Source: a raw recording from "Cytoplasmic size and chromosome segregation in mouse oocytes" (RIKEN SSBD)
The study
The authors artificially halve or double the cytoplasm of mouse oocytes, film controls alongside, and ask whether cytoplasmic size affects the acentrosomal spindle, chromosome alignment and anaphase entry in meiosis I.

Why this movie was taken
It is one of many recordings collected to compare meiosis I in oocytes of different cytoplasmic size; the file name links it to Figure 1C. Whether this oocyte is halved, doubled or a control was not recorded, nor was the stage at the first frame. Left panel: confocal fluorescence, a maximum projection of 11 planes 4 µm apart, so depth is lost. The archive names no markers: green (EGFP channel) is probably spindle microtubules and magenta (mCherry channel) probably chromosomes, both inferred. Right panel: transmitted light, middle plane only. 200 frames, about 5.03 min apart, 0 to 1000 min; 0.119 µm per pixel, field 53 µm. Jumps of the whole field are probably the microscope re-centring on the chromosomes. Images are smoothed, gamma 0.8, with one fixed contrast per channel, so a weak channel can show mostly background; bleaching is uncorrected. Ten frames are missing and black.

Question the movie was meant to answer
How do the spindle and chromosomes behave over time in this oocyte, and does that depend on cytoplasmic size?

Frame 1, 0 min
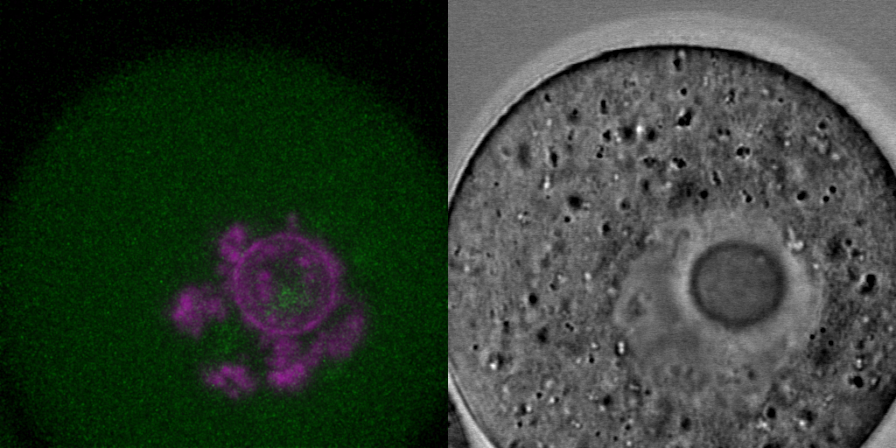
This is a mouse oocyte still at, or very near, the germinal-vesicle stage, before a spindle has formed. In the transmitted view, a granule-free nucleus holds one large, dense nucleolus about 11 µm wide. Chromatin, the probable mCherry signal, rings the nucleolus and forms several clumps around it, a configuration known from other work in fully grown oocytes. The probable microtubule reporter is diffuse through the cytoplasm, with no fibres or asters resolved. The nuclear border looks uneven in places, so envelope breakdown may be near, but this frame cannot show that.

Once the oocyte resumes meiosis, Cdk1 activity normally dismantles the envelope and nucleolus and condenses the bivalents. Lacking centrosomes, mouse oocytes then assemble microtubules around the chromosomes from many organizing centres and sort them into a bipolar spindle. The bivalents align, the spindle checkpoint restrains APC/C until kinetochores are attached, and anaphase I ends with polar body extrusion. The experiment asks whether cytoplasmic volume, by supplying spindle components and diluting nuclear factors and checkpoint signals, changes spindle size, alignment or anaphase timing.

The cytoplasmic outline in the fluorescence projection fits a circle about 56 µm across, smaller than the usual 70–80 µm. Halving the volume of a 70–75 µm oocyte would leave one of 56–60 µm, so it may be a halved oocyte. The projection spans about 40 µm of depth, which makes an off-equator view a less likely explanation, though it is not excluded.

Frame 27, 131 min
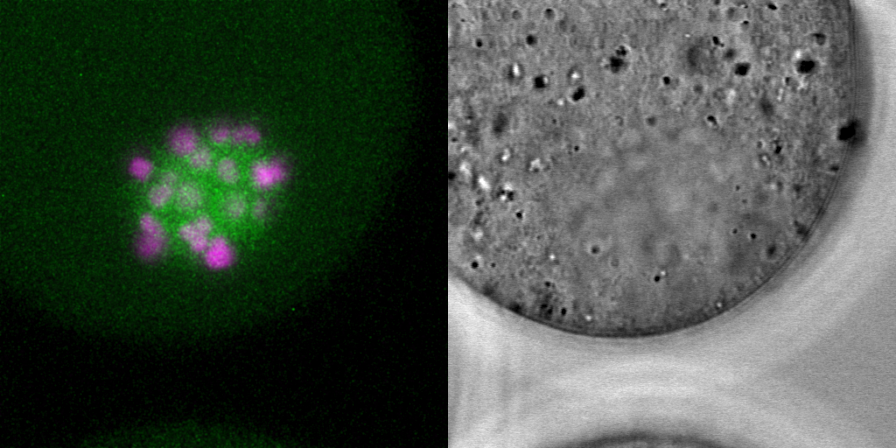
Nuclear envelope breakdown has occurred and the oocyte is in prometaphase, assembling microtubules around its bivalents without yet forming a clearly bipolar spindle. By 5 min the nuclear border and nucleolus were already gone from the imaged plane, leaving a patch poor in granules, and the perinucleolar chromatin ring had contracted and brightened. Over the next 15 min the ring tightened and the clumps compacted further, as expected when Cdk1 condenses the bivalents.

By 30–35 min the probable microtubule reporter had concentrated among the chromosomes, where chromosome-derived signals such as Ran-GTP probably promote assembly, as in other oocytes. The bivalents separated between 45 and 65 min. Change then slowed: they now dot a rounded, very slightly oval mass about 18 µm across, many at its rim, with no metaphase plate. This resembles the microtubule-ball stage described in mouse oocytes, though a pole facing the viewer would be hidden by projection.

The assembly has shifted from about 4–7 µm to about 13 µm off the cell centre, mostly between 30 and 75 min, by an unknown mechanism. The cell outline still fits a diameter near 56 µm in the early frames, favouring a halved oocyte.

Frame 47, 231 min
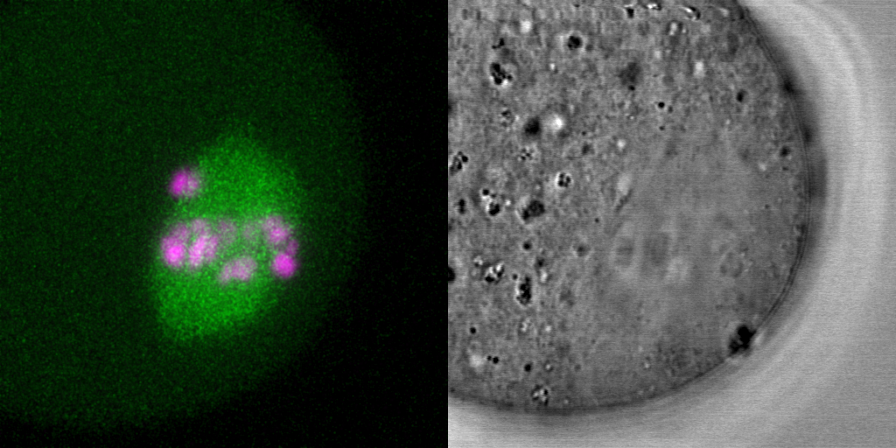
The oocyte has sorted its microtubule ball into a bipolar spindle and is gathering its bivalents at the equator, so it is now in late prometaphase. Elongation came first: the microtubule mass was slightly oval by 166 min and reached about 30 µm by 181–196 min, with bivalents still scattered along its length. In other mouse oocytes, kinesin-5 drives this elongation by sliding antiparallel microtubules apart.

Congression followed, mainly between 196 and 231 min, probably through chromokinesins and developing kinetochore attachments. Most bivalents now form a loose equatorial band, but one, or a close pair, lies about 7 µm toward a pole at the spindle edge. Whether its attachments are faulty or still engaging the checkpoint is not visible.

The spindle now measures about 26 µm; it may have compacted or tilted out of plane. It has also turned roughly 45° yet lies nearly parallel to the nearest cortex, about 15 µm off centre. No anaphase is visible.

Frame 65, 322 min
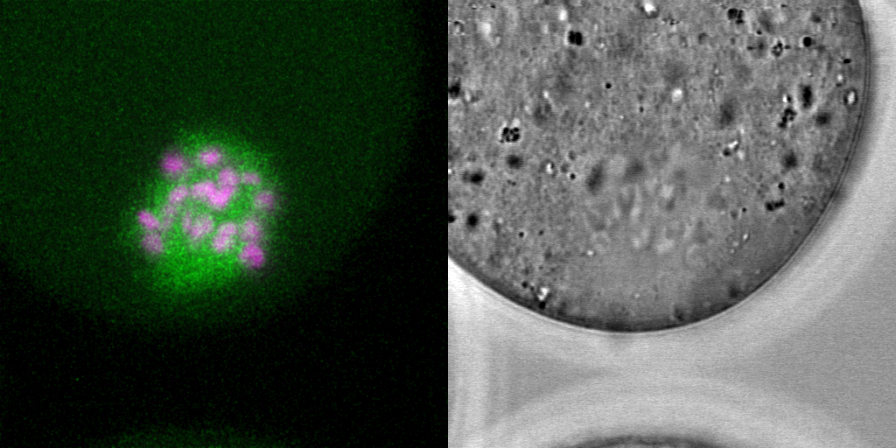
The oocyte has finished congression and now holds its bivalents at metaphase I without entering anaphase. Alignment was unsteady on the way. The pair seen off the equator at 231 min was rejoining the band by 241 min, but a different bivalent, on the opposite side of the spindle, moved out of the band from 236 min and lay about 10–11 µm from the equator, close to the same pole, at 241–246 min. It moved back over the next 20 min, and by 271 min no bivalent was visibly off the equator. Such an excursion fits an attachment that was lost or mono-oriented and then corrected, though attachments are not reported here. By 291 min the plate was tight and edge-on, about 17 µm wide and 5 µm thick, across a barrel-shaped spindle about 23 µm long.

The apparent scattering since then is probably a change of orientation, not lost alignment. At 307 min separate bivalents filled a disc also about 17 µm across, over a rounded microtubule profile, as expected when viewing down the pole-to-pole axis; now the spindle looks partly tilted. Whether the spindle turned within the cytoplasm or the whole oocyte rolled cannot be told. Projection cannot exclude slight misalignment.

The chromosomes remain roughly 13–14 µm from the nearest visible cortex, showing no clear migration. Some five hours after envelope breakdown, APC/C probably remains restrained while attachments mature, though this movie does not report checkpoint activity.

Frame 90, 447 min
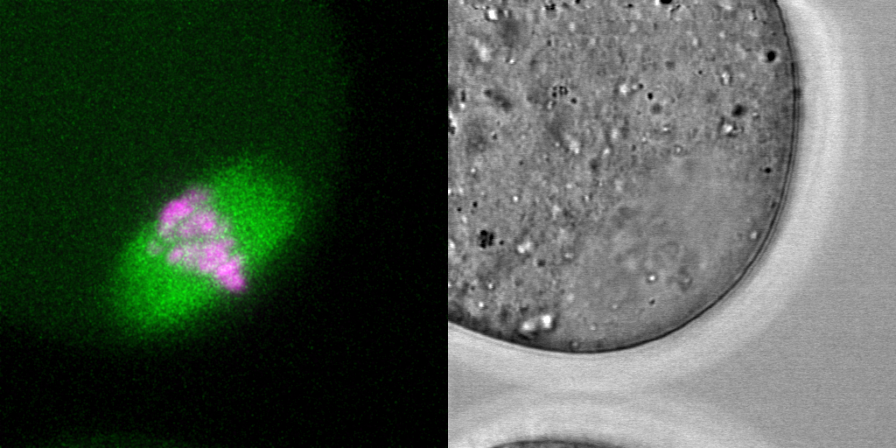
The oocyte is still in metaphase I, about 7.4 hours after envelope breakdown. Its bivalents have stayed in one plate, with no homologue separation. From 342 to 407 min most bivalents were individually visible in a disc about 15–17 µm across, seen nearly along the spindle axis. By 447 min they form a band across a side-on spindle, which supports the earlier reading that the scatter was orientation. The band is still thick and uneven, probably from residual tilt, so one slightly off-plate bivalent cannot be excluded.

The spindle turned mainly after 407 min, either within the cytoplasm or as the oocyte rolled. It is also longer and slimmer than at 291 min: it has gained about 4–5 µm in length, and its plate has narrowed from about 17 to 14 µm. The plate was edge-on at 291 min, so foreshortening was slight then and the lengthening is probably real. A slimmer, longer spindle fits continued sorting and focusing of its microtubules.

The plate centre now lies about 10 µm from the nearest visible cortex, and the spindle runs roughly parallel to it. The projected distance fell gradually, from about 13 µm at 312 min through 12 µm by 342–402 min, in end-on as well as side-on views. This favours a slow approach to the cortex, which in other mouse oocytes depends on actin, although projection cannot prove it.

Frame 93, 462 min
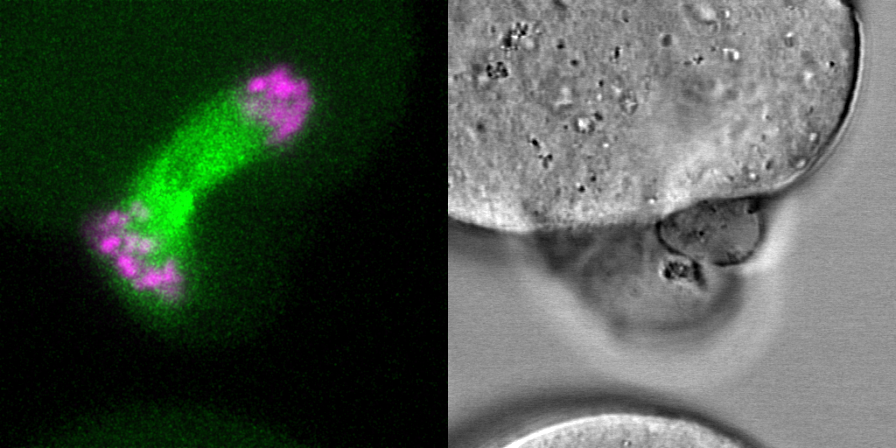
The oocyte has gone through anaphase I and is extruding its first polar body, about 7.5 hours after envelope breakdown. APC/C probably triggered this abruptly by activating separase and cleaving arm cohesin. Homologues were already in two groups about 11 µm apart at 452 min and 22 µm apart at 457 min, a rate of about 2 µm per minute. Separation then slowed, reaching about 25 µm. No chromosome is left behind in the midzone from 457 min, although one trails the polar-body set by a few micrometres; projection prevents a reliable count.

The spindle was still roughly parallel to the cortex at anaphase onset. A blurred, partly out-of-plane protrusion was present by 457 min and now overlies one chromosome set, while the other remains over the oocyte. The microtubules between them have narrowed and bent, brightest near the protrusion's neck, where an actomyosin furrow is probably squeezing the midzone. At 457 min the midzone was notched mainly on its cortex-facing side, so the furrow may have cut in unevenly. Cytokinesis is not visibly complete. The oocyte-side chromosomes have clustered tightly; the others remain distinct. A smaller lobe beside the protrusion may be part of it or a separate bleb.

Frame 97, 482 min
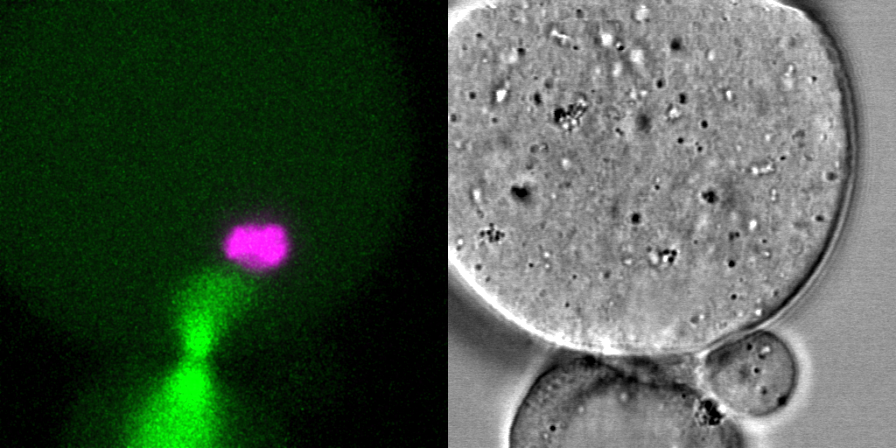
The oocyte is closing its division furrow, pinching the anaphase spindle into an hourglass midzone that joins it to a large first polar body. The chromosome sets kept separating, but slowly, from about 25 µm at 462 min to 33 µm at 477 min, probably as antiparallel microtubules slid apart. The waist narrowed to about 3 µm by 477 min, then held. A thin dim band crossed it, perhaps a dense midbody overlap that excludes the reporter. Microtubules still span the neck, so abscission is not shown.

Each set has condensed into one mass, although the polar body's set is now outside the field. Microtubules near the oocyte's set are dimmer, suggesting disassembly; no new metaphase II spindle is evident.

The polar body is about 27 µm wide, a little under half the 56 µm oocyte. In one study of mouse oocytes this ratio averaged 41–43% in controls and only values above 50% counted as large (PMC7341875), so this polar body is at most modestly enlarged for its oocyte. Any excess could come from a spindle that started anaphase parallel to, and about 10 µm inside, the cortex. In other mouse oocytes the anaphase spindle itself moves into the cortex and makes a tight protrusion, and polar bodies are larger when that movement fails (PMC6168559).

The smaller lobe is now a distinct 11 µm sphere without detectable chromosomes, favouring a separate bleb or fragment.

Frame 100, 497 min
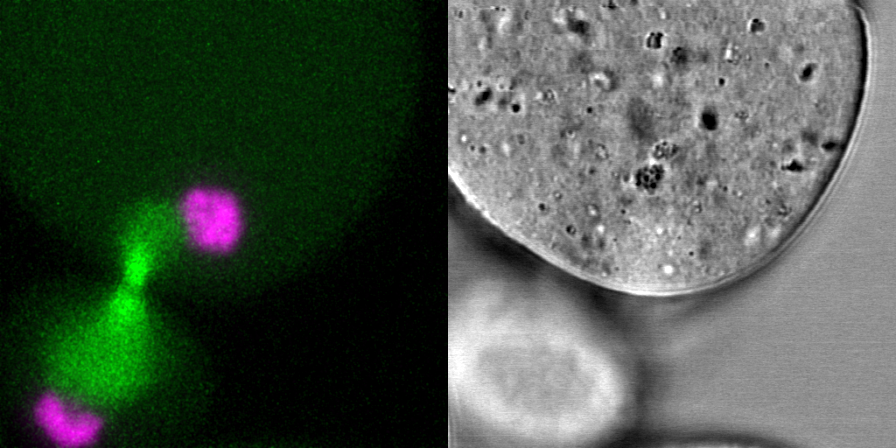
The oocyte is in late telophase I, with anaphase elongation apparently over and its midzone thinning. The polar body's chromosomes, back in view at 497 min, lie about 29 µm from the oocyte's set, no farther than the 33 µm at 477 min. The shorter distance probably reflects tilt, since the polar body and smaller sphere left focus as the oocyte appeared to roll.

The probable microtubule reporter has faded and spread on both sides of the neck, supporting disassembly. Its diffuse cytoplasmic level has not fallen, so bleaching is an unlikely cause, although defocus may contribute. The waist is still about 2.5–3 µm wide, and its dim band persists, consistent with a midbody. This bridge is still continuous, so abscission is not shown.

The oocyte's chromosome mass changed from an elongated bar to a rounder, dimmer, mottled patch about 7 µm across beside the bent spindle end. It probably turned toward face-on, though slight loosening is possible. No new microtubules surround it, so metaphase II spindle assembly has not visibly begun.

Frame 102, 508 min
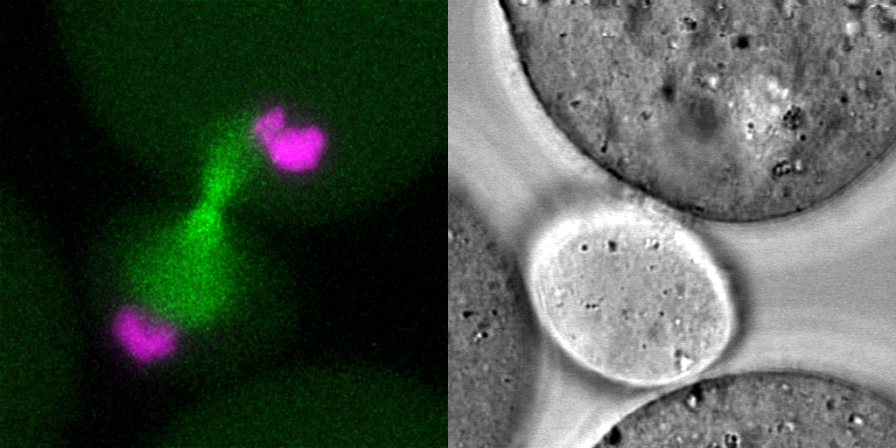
The oocyte is holding in late telophase I: a microtubule bridge still joins it to the polar body, and its division geometry has barely changed. The chromosome sets remain about 29 µm apart, supporting the view that anaphase elongation has ended. The probable microtubule reporter is slightly dimmer across the neck, consistent with slow disassembly, while the roughly 2.5–3 µm waist persists. Its dim band is now harder to distinguish, and continuous signal leaves abscission unproven.

The oocyte's chromosomes went from a rounded mass at 503 min to a compact mass with a small side lobe at 508 min. They may have turned or begun rearranging, but one frame cannot separate these, and no new spindle surrounds them.

The polar body entered focus at 503 min as a granular oval of about 24 by 21 µm, slightly smaller than the earlier 27 µm estimate. It sits close against neighbouring cells with no visible zona between them, so the oocytes were probably zona-free, which alone does not identify the size group.

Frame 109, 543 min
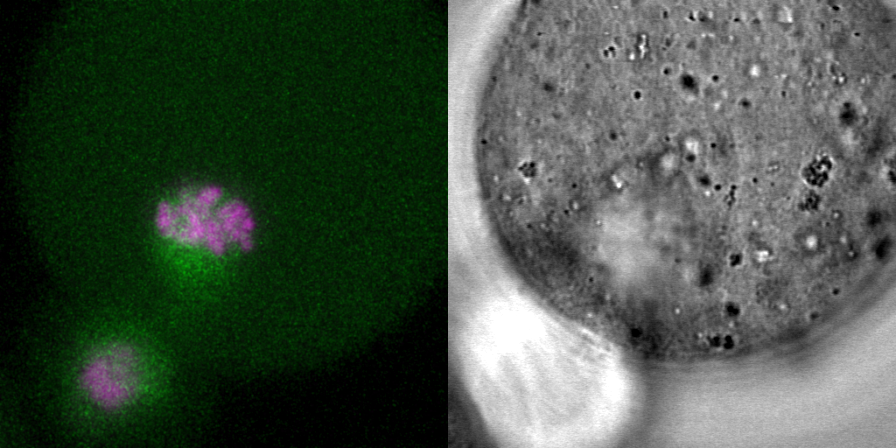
The oocyte is leaving telophase I and, without visibly forming a nucleus, is probably entering meiosis II. Its chromosome mass began loosening from the small side lobe by 513 min, so the change at 508 min was probably early rearrangement rather than turning alone. It opened most clearly between 523 and 533 min, and by 543 min distinct condensed chromosomes, presumably dyads, fill a patch about 12 by 8 µm. In other mouse oocytes, rebounding Cdk1 activity and Mos/MAPK signalling support this direct transition.

The midzone kept losing probable microtubule signal, continuing the decline since about 490 min. It thinned to a faint thread with a dot at the neck by 533–538 min and is undetectable at 543 min. The cytoplasmic level stayed constant, so disassembly is the likely cause rather than bleaching. The two chromosome sets also came to lie only about 22–24 µm apart, from 29 µm at 508 min, through tilt or recoil of the weakening midzone. Abscission remains unproven.

Microtubules persist on the polar-body-facing side of the oocyte's chromosomes, and weak signal now mingles with them. This may be early spindle assembly or a midzone remnant; no bipolar spindle exists yet. The polar body's chromosomes look dimmer and blurrier, from defocus or decondensation.

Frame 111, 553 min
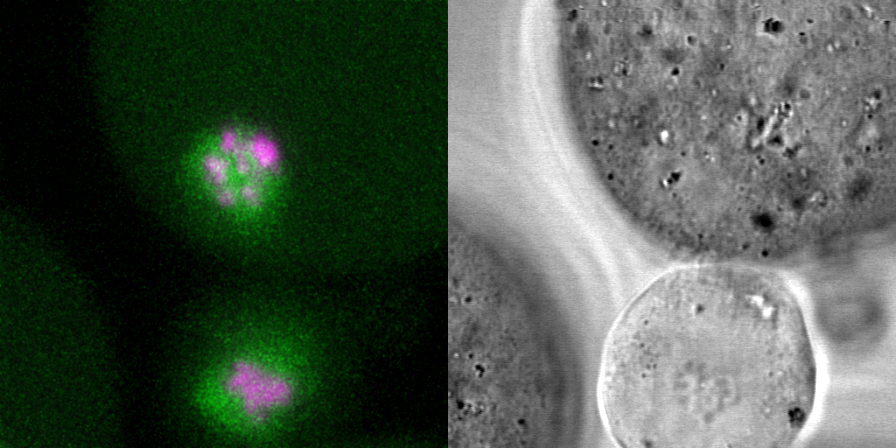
The oocyte is building microtubules around its retained chromosomes, supporting direct entry into meiosis II prometaphase. At 548 min the probable microtubule reporter was still strongest on the polar-body side, with one chromosome or small group set apart. By 553 min it fills the spaces between separate chromosome clumps, spread over about 9 µm, and surrounds most of them. Chromatin-driven assembly is probably replacing the telophase remnant, but the oocyte seems to have rolled, so part of the change may be viewpoint. No two poles or plate are evident.

The polar body, now in focus and about 26 µm wide, holds an irregular, condensed chromosome mass with microtubules along one side. Transmitted light shows a cluster of small bodies at that position and no clear nuclear envelope, so its earlier blur was probably defocus rather than decondensation. Its large cytoplasm may help sustain an M-phase-like state. No midzone thread is detectable between the two cells, supporting disassembly, but abscission remains unproven.

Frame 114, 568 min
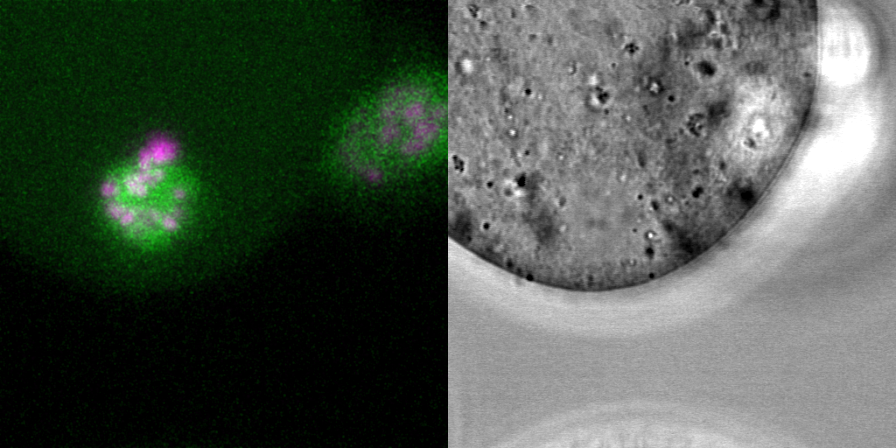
The oocyte is in meiosis II prometaphase, gathering its new microtubules into a rounded ball without visible poles or a plate. By 568 min the probable microtubule reporter fills a mass about 12 µm across, with most chromosomes near its rim, resembling the meiosis I ball. This supports chromatin-driven assembly, because the arrangement persisted as the viewpoint changed. One bright chromosome group remained at or beyond the edge throughout, perhaps not yet captured or simply separated by projection.

The polar body is following a similar course. Its condensed mass loosened by 558 min and became separate clumps by 563 min, which now spread over roughly 11 µm within microtubule signal. Its unusually large cytoplasm probably supplies enough tubulin and M-phase activity, though neither is measured here and defocus blurs the pattern. No nucleus is evident.

The polar body has swung around the oocyte, probably as the pair rolled. No bridge is detectable, but abscission remains unproven.

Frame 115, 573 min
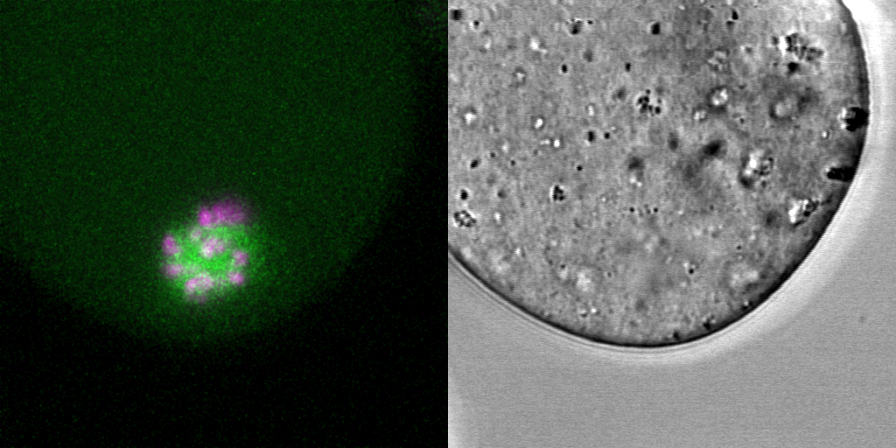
The oocyte is still in meiosis II prometaphase, and its microtubule ball has changed little. It remains rounded, about 11 µm across, with no visible poles or plate. The separate chromosome clumps, mostly ringing its rim, suggest that forces pushing chromosomes outward still outweigh congression.

The outlying chromosome group now lies closer, roughly 5.5 µm from the ball's centre instead of 6.5 µm, and appears as at least two clumps touching the ball's edge. It may be joining the ball, but the polar body's disappearance shows that the viewpoint changed, so another roll could produce the same view.

The ball remains about 10 µm from the nearest visible cortex, giving no sign of migration. The polar body has almost left view, farther than re-centring alone explains, so its chromosomes and any bridge cannot be assessed. The oocyte's outline fits about 53 µm, roughly what a 56 µm cell would retain after losing a polar body of about 26–27 µm.

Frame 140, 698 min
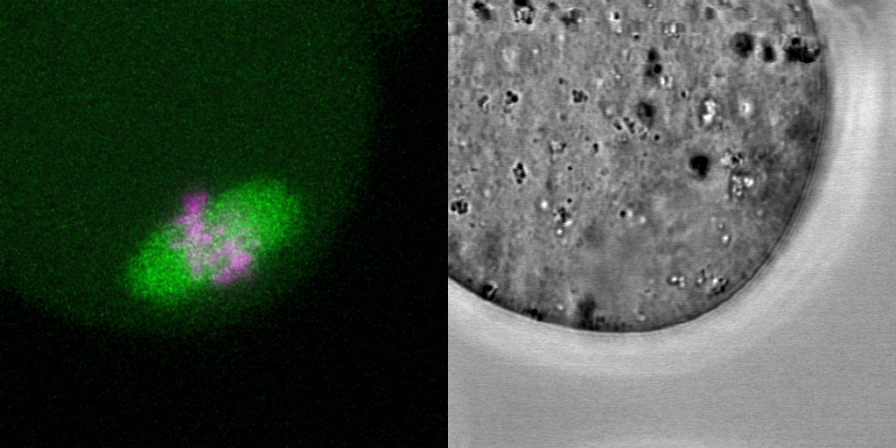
The oocyte has built a bipolar meiosis II spindle and gathered its chromosomes around the equator, reaching late prometaphase or an imperfect metaphase II. The microtubule mass was still rounded at 593 min, about 13 µm across, with no separate outlying group, supporting that group's capture. It was oval by 598 min, and by 613 min a spindle over 20 µm long lay side-on with a broad chromosome band. Antiparallel sliding probably elongated it over these 15–20 min, although a spindle already bipolar but seen end-on would have looked equally round before it turned.

Alignment was less steady. From 618 min chromosomes trailed toward one pole, and at 633 min one elongated chromosome or pair lay about 8–9 µm from the equator. By 638 min none was so far out, through renewed congression or a change of tilt. The band remains uneven, roughly 6 µm thick, without sister separation.

Spindle length has since barely changed. The spindle occupies a granule-poor zone about 9–10 µm inside the nearest visible cortex and runs nearly parallel to it, showing no clear migration. Emi2 normally restrains APC/C in metaphase II, but arrest is not yet demonstrated here.

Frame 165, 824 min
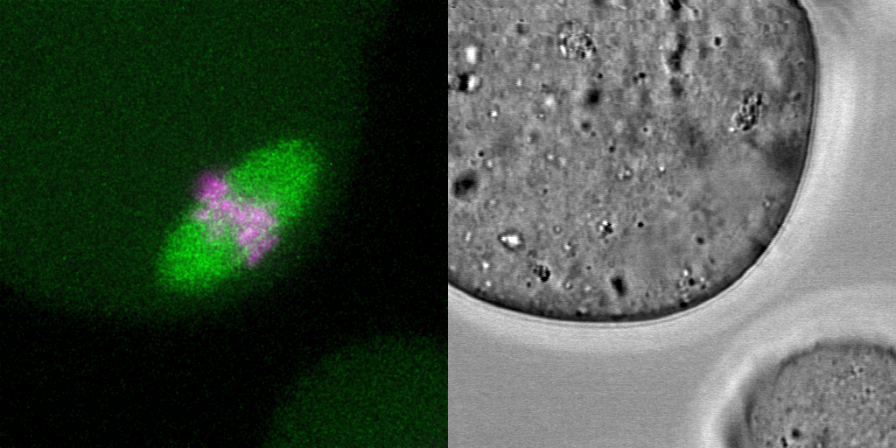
The oocyte is probably holding in metaphase II: its bipolar spindle has persisted for about 3.5 hours without sister separation. It has also settled. Until about 724 min its chromosomes were spread over some 12–13 µm along a projected spindle slightly shorter than now; by 769 min they formed a band about 9 µm deep overall across a spindle near 23–25 µm, and both have held since. Completed congression could produce this, but a turn to a more side-on view would narrow the band and lengthen the spindle together, so the two cannot be separated. The chromosomes have been near the equator since 658 min, about as long as the meiosis I plate lasted. This supports Emi2-mediated arrest without proving it.

Alignment is not perfect. One chromosome or small group at the spindle edge lay about 4–5 µm off the equator at 739 min and drew back to the band over the next 30 min; one still protrudes beyond the microtubules. Unsteady attachments or tilt could explain this.

The spindle still runs parallel to the nearest visible cortex, about 10 µm inside it, with no clear migration. A granular cell entering view may be the polar body or a neighbour.

